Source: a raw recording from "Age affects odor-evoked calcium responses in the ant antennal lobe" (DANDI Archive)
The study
The authors image calcium in the antennal lobe of living clonal raider ants (Ooceraea biroi) of two ages, about two weeks (nurse-like) and about two months (forager-like), to ask whether odour coding differs with age. Ants received five general odorants or two alarm pheromones, at 3% or 48% in paraffin oil, or the solvent alone.

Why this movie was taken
It is one trial of that collection, not chosen for its content: a 61-day-old worker given 3% propionic acid, a general odorant, triggered from 2.4 to 7.4 s. GCaMP6s in Orco-positive olfactory sensory axons brightens as calcium rises. Two-photon imaging of the right antennal lobe; up is lateral, right anterior. Top row: mean of 4 planes 25-70 µm deep; bottom row: mean of 4 planes 85-130 µm deep. Left: fluorescence, with contrast set per row. Right: dF/F against the first 3 volumes (dark grey no change, brighter a rise, black a fall). 40 volumes, 1.21 s apart, 0 to 47.18 s; pixels 0.385 µm. Only 8 of 33 planes are used, so some glomeruli are missed. Planes are aligned in x and y only: depth shifts can give flicker or lobe-wide mottling, and bleaching slow dimming.

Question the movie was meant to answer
Does calcium in the antennal lobe change around the odour period, and if so where, when and for how long?

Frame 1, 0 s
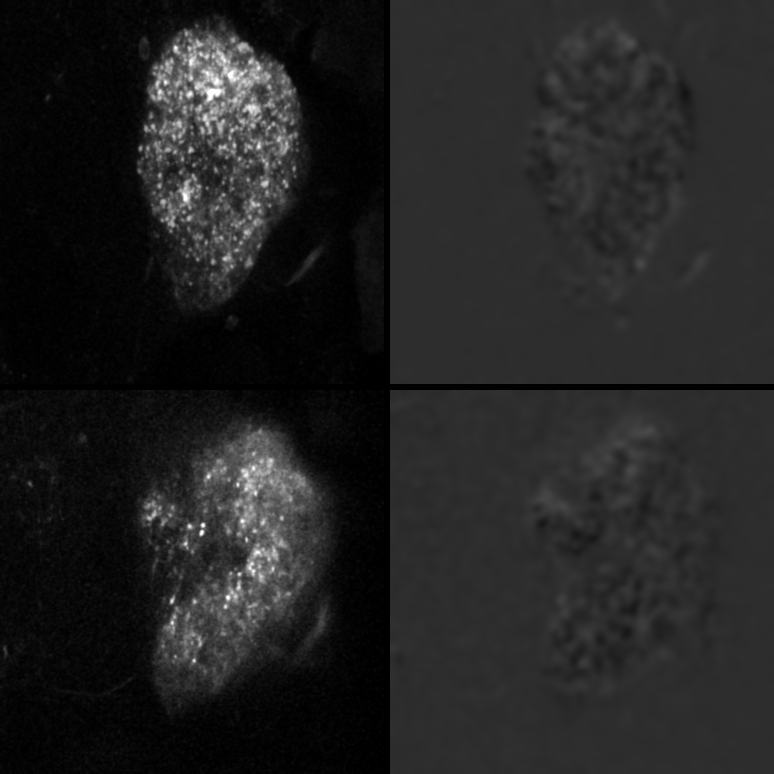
The antennal lobe is resting before the odour trigger, with no glomerulus standing out as active. Orco-positive sensory neurons in the antenna send their axons here and end in glomeruli, compact knots of neuropil where they synapse onto projection neurons and local interneurons. In insects generally, neurons expressing the same receptor converge on the same glomerulus, so an odour's identity is read as the set that responds. Clonal raider ants have about 500 glomeruli, a number tied to their large odorant receptor family.

GCaMP6s sits only in the sensory axons, so it reports the lobe's input rather than its output. Baseline fluorescence already outlines that input: bright puncta, probably axon varicosities and terminals, pack the shallower neuropil, while deeper down the axons form a crescent around a weakly labelled core, with a small separate cluster on the posterior side. dF/F shows only fine mottling, expected because this volume is part of its own baseline.

The trial asks whether 3% propionic acid raises calcium, and in which glomeruli. Many insects detect small acids largely through ionotropic receptors that do not need Orco, so a response here could be restricted, or partly invisible to this reporter.

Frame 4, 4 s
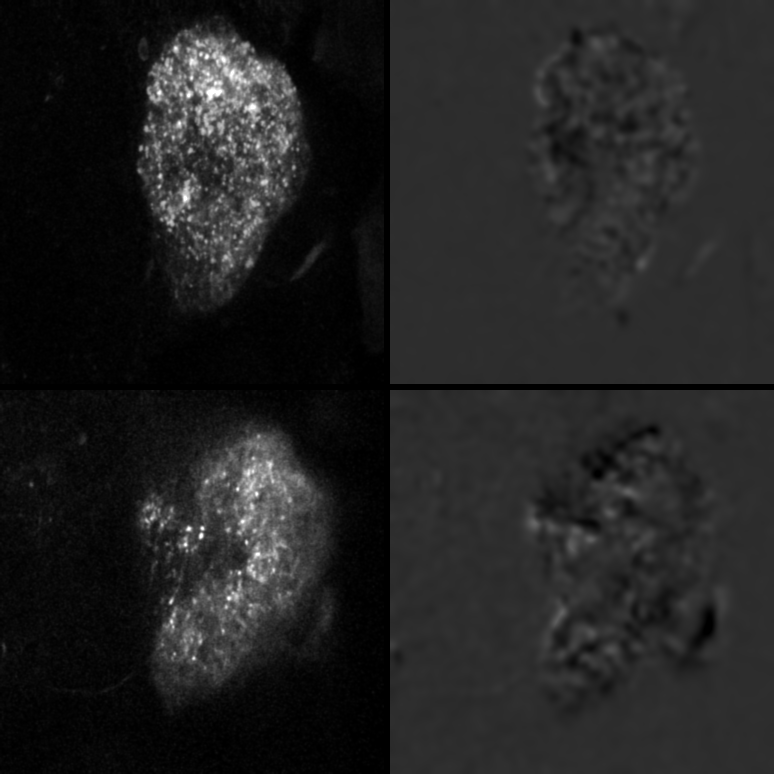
The axons of one deep glomerulus may already be taking in calcium, just over a second past the trigger, although brain movement makes this hard to prove. At about 2.4 s a compact, rounded patch on the posterior side of the weakly labelled core brightened by about a fifth over the two earlier volumes, while the rest of the lobe was at its calmest. Its size and shape suggest a single glomerulus. By 3.6 s it is slightly brighter still, now mixed with the motion pattern. If this is the first calcium entry into its terminals, dF/F understates it, because the 2.4 s volume belongs to the baseline.

Most other changes come from the brain shifting: rises and falls sit side by side along the deep lobe's edges and bright axon clusters, and the separate strip of tissue beside the lobe fades in the deep planes too. Calcium entry into terminals would not dim that strip, whereas a depth shift could. The ant may have moved, but one trial cannot link that to the odour.

The shallower neuropil shows only mottling.

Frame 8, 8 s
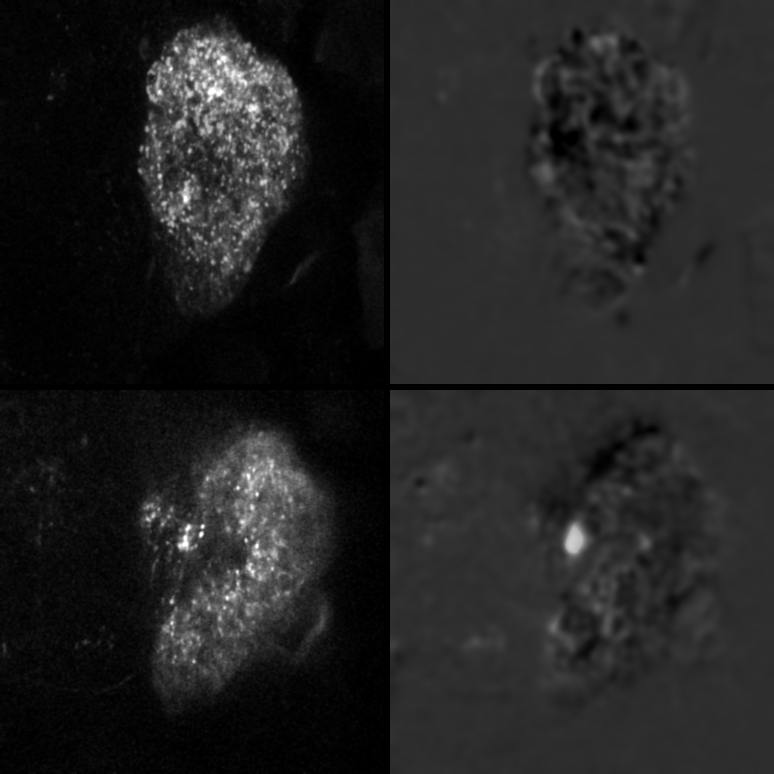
One glomerulus is now taking in strong sensory input: the deep candidate on the posterior side of the weakly labelled core. Its calcium is weakly raised at 4.8 s, about a quarter above baseline, climbs steeply to about 75-80% by 6.1 s, and reaches about 120% by 8.5 s, a second after the trigger ended. The bright axon endings there also brighten in raw fluorescence. At 4.8 s the surrounding deep tissue closely matches its position at 1.2 s, and later the signal holds its place while the motion pattern around it reverses and changes, so a depth shift is an unlikely cause.

Probably propionic acid, or something in the puff, drives Orco neurons of one receptor type, whose spikes open calcium channels in their converging terminals. The patch has brightened in every volume since 2.4 s, so that faint rise was probably the onset. The slow build-up could combine odour delivery with GCaMP6s's slow rise. Slow indicator decay or lingering odour could explain the persistence.

No other sampled glomerulus responds convincingly; the shallow mottling looks like motion.

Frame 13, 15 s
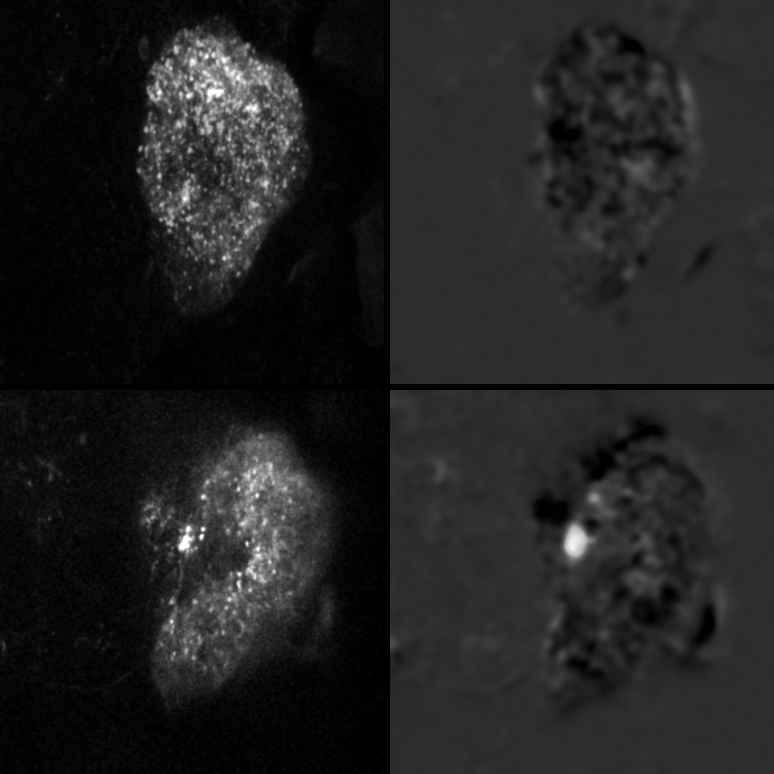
The responding glomerulus is still gaining calcium: its signal climbs from about 120% above baseline at 8.5 s to nearly 190% at 14.5 s, about seven seconds after the trigger ended. GCaMP6s usually loses much of its signal within a few seconds once calcium falls, so slow indicator decay alone, offered earlier, cannot explain a continuing rise. The axons are probably still admitting calcium, because odour lingers in the air or on the antenna, or because these neurons keep firing after it clears. Slow calcium removal could let it accumulate.

Brain movement complicates the exact size: the neighbouring posterior axon cluster, the lobe's edge and the outside strip all dim toward the end, and the patch becomes wider and rounder. A faint small spot just lateral to it, present from about 11 s, is a single bright punctum in raw fluorescence, probably one axon varicosity, far smaller than a glomerulus. It could simply have moved into the plane. A shallow posterior patch stays dim even when the mottling calms; reduced resting input is possible, but a depth shift is likelier.

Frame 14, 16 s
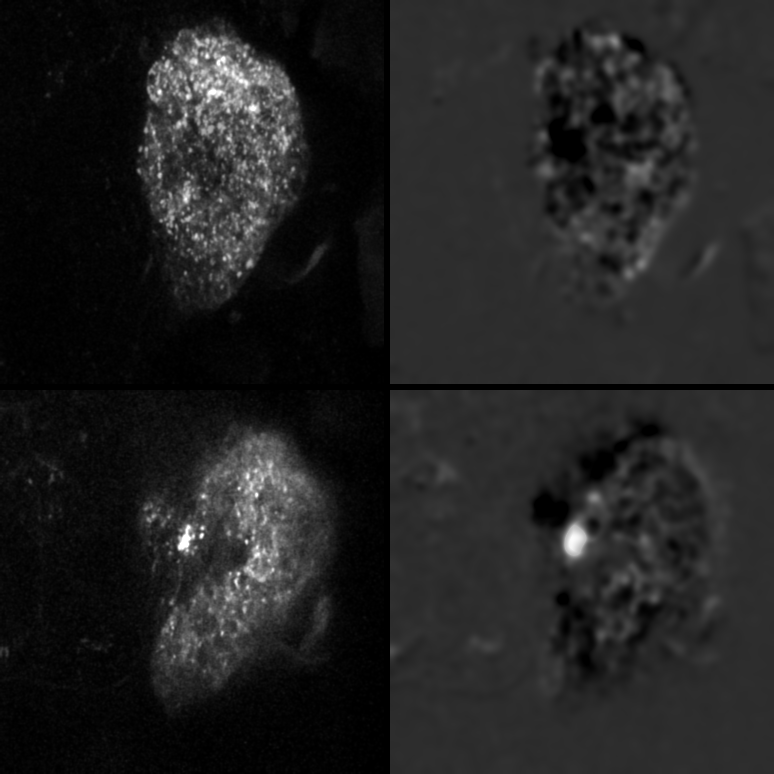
The responding glomerulus reaches its highest calcium so far, a little over 200% above baseline, during an abrupt brain movement about eight seconds after the trigger ended. Within one 1.2 s volume the strip of tissue beside the lobe flips from a fall to a rise at both depths, and the shallow mottling coarsens. The glomerulus keeps its place and shape and only strengthens slightly, continuing the climb of the previous volumes, so its sensory axons are probably truly active. Calcium entry into these terminals still matches or exceeds removal.

The shallow neuropil is mostly being resampled at a new depth. A rounded outline, probably the border of one glomerulus, comes into view at its posterior-lateral corner, while the dim posterior patch widens and a dark spot nearby becomes stronger. This timing favours a depth shift over inhibited input for that patch, and the brighter anterior-medial edge likely has the same cause.

The faint spot lateral to the responder also survives, but it remains one small punctum, so recruitment of a second glomerulus is not established.

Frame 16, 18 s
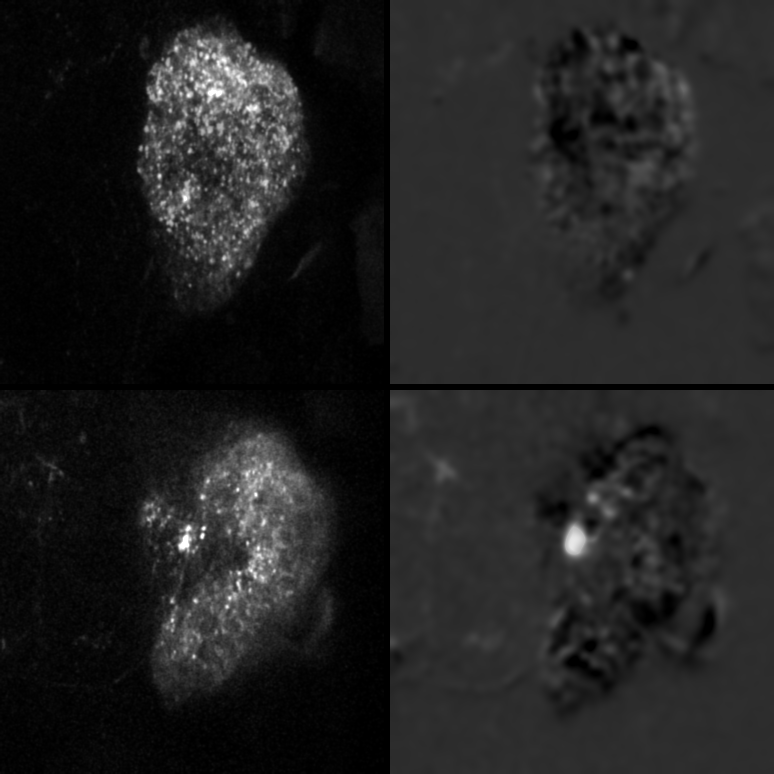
The responding glomerulus still holds its calcium high about eleven seconds after the trigger ended, while the brain swings back from its movement and past its starting position. Over two volumes the strip beside the lobe goes from a rise, through little change, to a fall at both depths. The shallow mottling drops sharply and then partly returns, and the rounded glomerular border fades. The responder stays bright through both directions of movement, though slightly smaller and weaker than at 16 s, so its sensory terminals probably still have raised calcium; the slight decrease could be resampling or early decay.

The dark posterior axon cluster partly recovers as the brain returns, so some of its earlier dimming was displacement. The shallow posterior patch shrinks too but stays dim even in the calmest volume, leaving some room for a real drop in resting input.

The faint spot lateral to the responder is now one of several small bright patches that appeared as the movement reversed, which weakens the case for a second recruited glomerulus.

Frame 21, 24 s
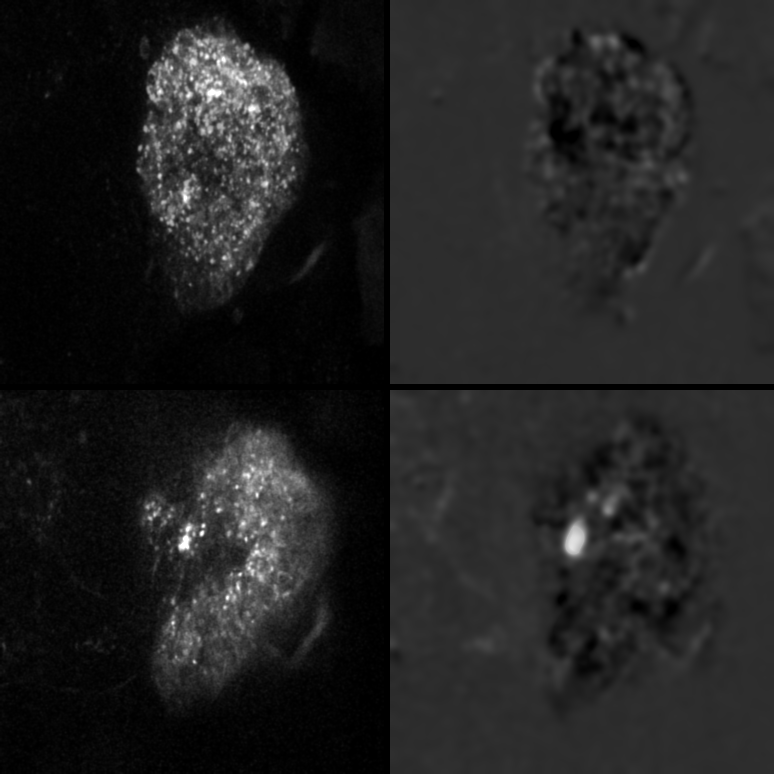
The responding glomerulus still has strongly raised calcium, now about 17 seconds after the trigger ended, although it has eased from its 16 s peak. Its dF/F sags to about 150% at 22 s and is about 165% at 24 s, still above its 8.5 s level, and its axon endings remain bright in raw fluorescence. Such a long plateau, after several seconds of odour, suggests the sensory neurons are still firing, perhaps because odour clings to the antenna, or that their terminals clear calcium unusually slowly. Input alone cannot separate these.

The brain keeps moving back and forth: the outside strip and the posterior axon cluster dim, recover and dim again. The responder lengthens in one position and rounds in the other, so part of the decrease could be resampling. Yet it is weakest at 22 s, when the deep tissue lies close to its starting position, so a modest real fall in calcium is possible.

The small patches lateral to it persist in both positions, partly reviving weak recruitment there, though a lasting shift could also leave them. The shallow posterior patch stays dim throughout.

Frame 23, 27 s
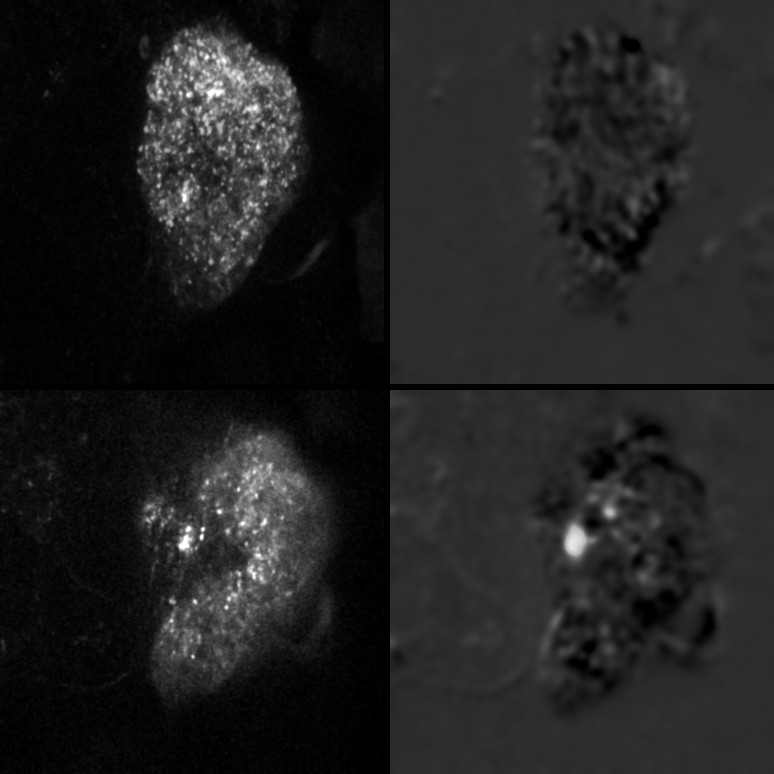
The responding glomerulus keeps its calcium high about 19 seconds after the trigger ended, with no further decline. Its axon endings stay bright in raw fluorescence, and the dF/F patch only rounds again as the brain shifts, with the deep lateral edge and the strip beside the lobe dimming together. Prolonged firing and slow calcium clearance both remain possible.

The shallow posterior patch, dim for many volumes, recovers by about half at 26.6 s, just as new falls appear along the lobe's medial tip. I had left room for a drop in resting input there, but recovery during this repositioning makes resampled tissue the better explanation.

Of the small patches lateral and anterior to the responder, one strengthens as a compact spot while its neighbour fades. In raw fluorescence it is a single bright punctum, probably one varicosity, that was not in view at the start. It could be weakly recruited, but the dark spot between it and the responder suggests displaced bright axons, so a second response remains unproven.

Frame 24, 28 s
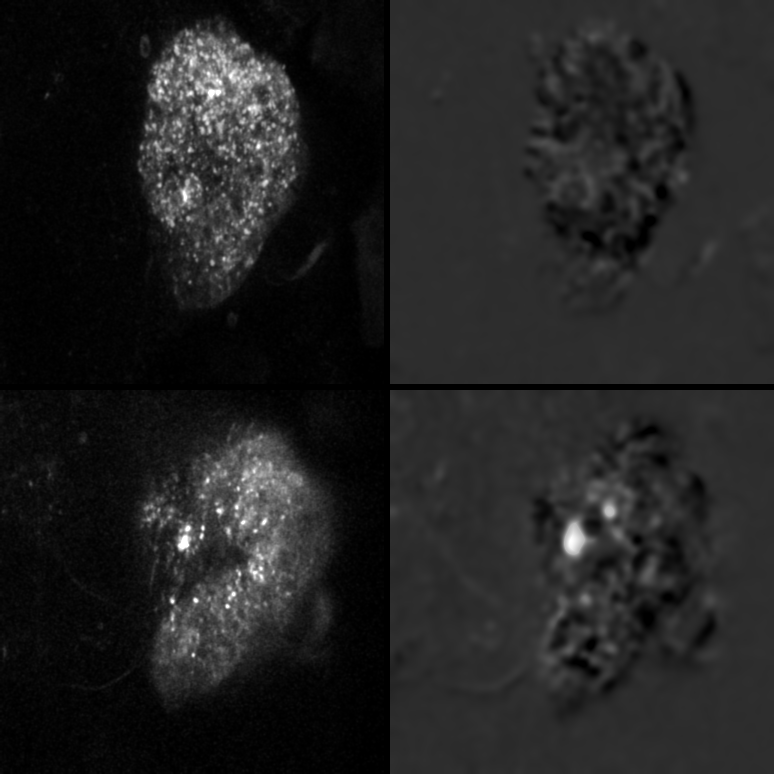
The responding glomerulus still holds its calcium high about 20 seconds after the trigger ended, and its signal strengthens, back to about its 16 s peak. Its dF/F patch lengthens toward the lateral side as it brightens, and its axon endings stay bright in raw fluorescence. The brain is meanwhile settling into a new position: the dark deep lateral edge breaks up and the strip beside the lobe darkens less, but the mottling inside the deep lobe coarsens and new axon puncta come into view. The extra brightness may therefore be resampling. Sustained calcium in its terminals remains the best reading, whether from continued firing or slow clearance.

The compact spot lateral and anterior to it keeps its place and is brighter than before. In raw fluorescence it is a bright bead on a fine axon that was out of view at the start, so displacement is the likelier cause, with weak activity not excluded.

In the shallower neuropil, the posterior patch stays only mildly dim and shows a faint rounded outline, perhaps a glomerular border. The falls toward the medial end and a new dark anterior edge fit resampling rather than reduced input.

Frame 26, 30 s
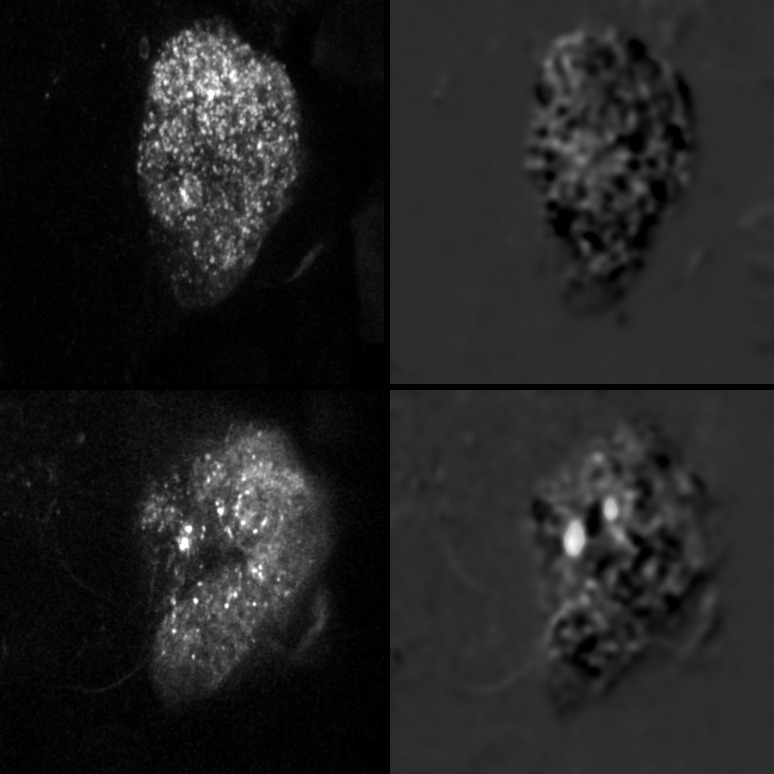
The responding glomerulus still holds raised calcium about 23 seconds after the trigger ended, through another brain movement. Its patch stretches toward the lateral side while its strength changes by only a few per cent, and its axon endings remain bright in raw fluorescence. That is too small a change, and too closely tied to movement, to count as calcium decline, so continued firing and slow clearance both remain open.

The movement is abrupt: the deep mottling has already coarsened by 29 s, whereas the shallow mottling stays calm at 29 s, then coarsens across the whole lobe one volume later, while the strip beside the deep lobe loses most of its darkening. In the deep lateral neuropil, a ring of bright puncta becomes clearer, probably axon endings around one glomerulus's border. A depth shift explains all this better than widespread input.

The compact spot lateral and anterior to the responder enlarges, and the dark spot between them deepens and lengthens. In raw fluorescence the spot is a bead on a fine axon now in the plane, while a pair of bright puncta between it and the responder fades. That paired change favours displaced axons, although weak recruitment is not excluded.

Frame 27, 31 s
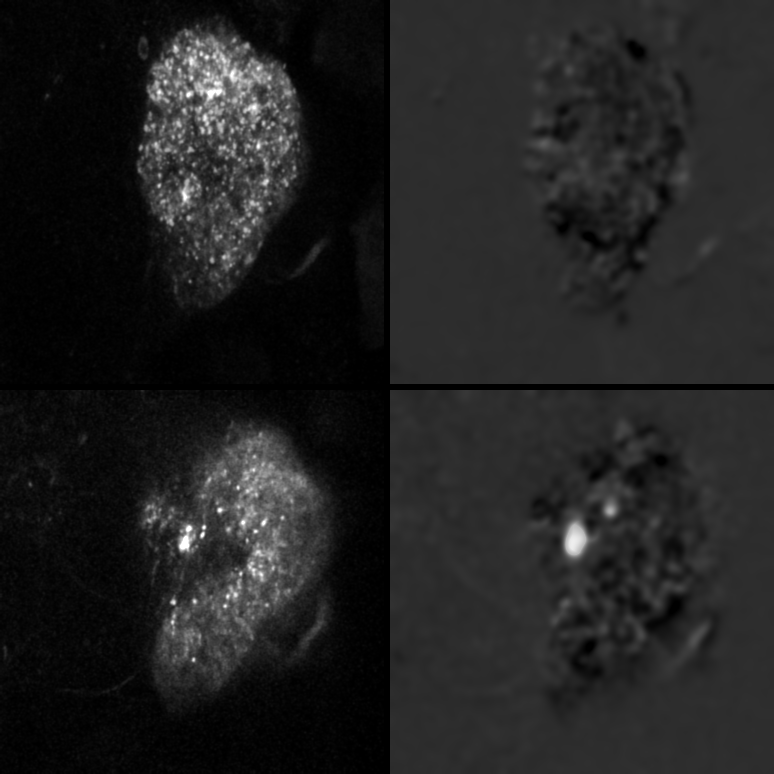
The responding glomerulus keeps its calcium high about 24 seconds after the trigger ended. As the brain moves back, its patch becomes shorter and rounder at nearly the same strength, and its axon endings stay bright in raw fluorescence. Its outline therefore follows the movement while its calcium does not. Continued firing and slow clearance both remain open.

The compact spot lateral and anterior to the responder shrinks and dims within one volume, just as the dark spot between them nearly disappears. Most of its strength at 30 s was therefore probably displaced bright axons. A small rise does remain with little dark partner, so weakly recruited terminals are still possible.

Elsewhere the mottling drops sharply at both depths, the deep lateral ring of puncta fades from view and the strip beside the lobe brightens, all fitting a return in depth. The dark band toward the shallow lobe's medial end persists, probably from incomplete return.

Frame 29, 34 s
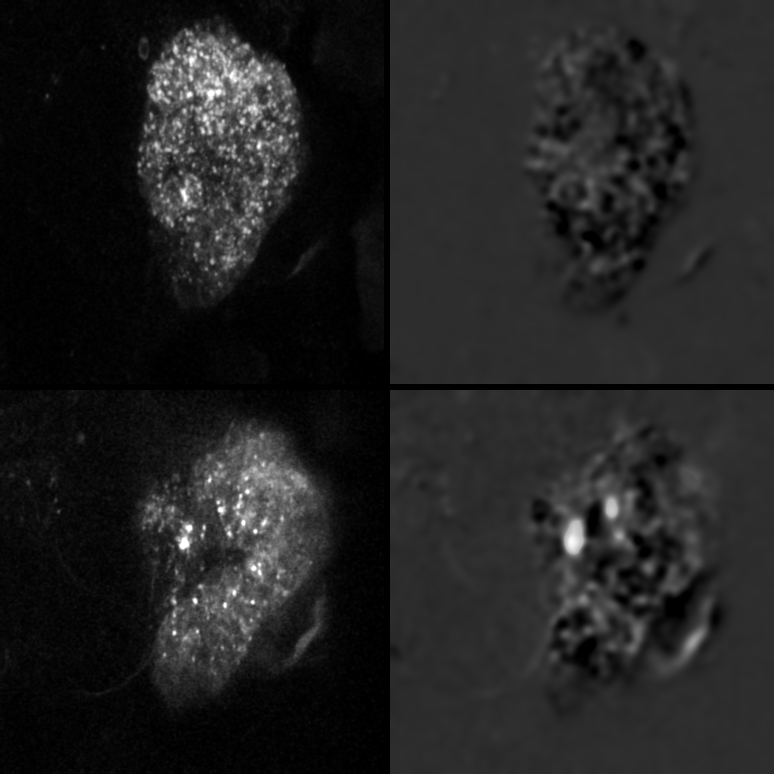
The responding glomerulus keeps its calcium raised about 26 seconds after the trigger ended, as the brain moves again. Its patch narrows and lengthens by 34 s without losing strength, and its bright axon endings persist in raw fluorescence. The same elongation came with movement at 30 s, so it reflects which part of the terminals is sampled rather than calcium decline. Prolonged firing and slow clearance still cannot be separated.

The compact spot lateral and anterior to it strengthens by 33 s, together with the dark spot between them, while the ring of bright puncta in the deep lateral neuropil reappears. This pair has now grown, shrunk and grown with movement, which further supports displaced axons over a second recruited glomerulus, although a weak response could lie underneath.

The strip beside the deep lobe brightens with dark flanks, the posterior axon cluster stays dim, and a rounded outline, probably a glomerular border, emerges in the shallow posterior neuropil. All fit tissue resampled at a new depth rather than widespread sensory input.

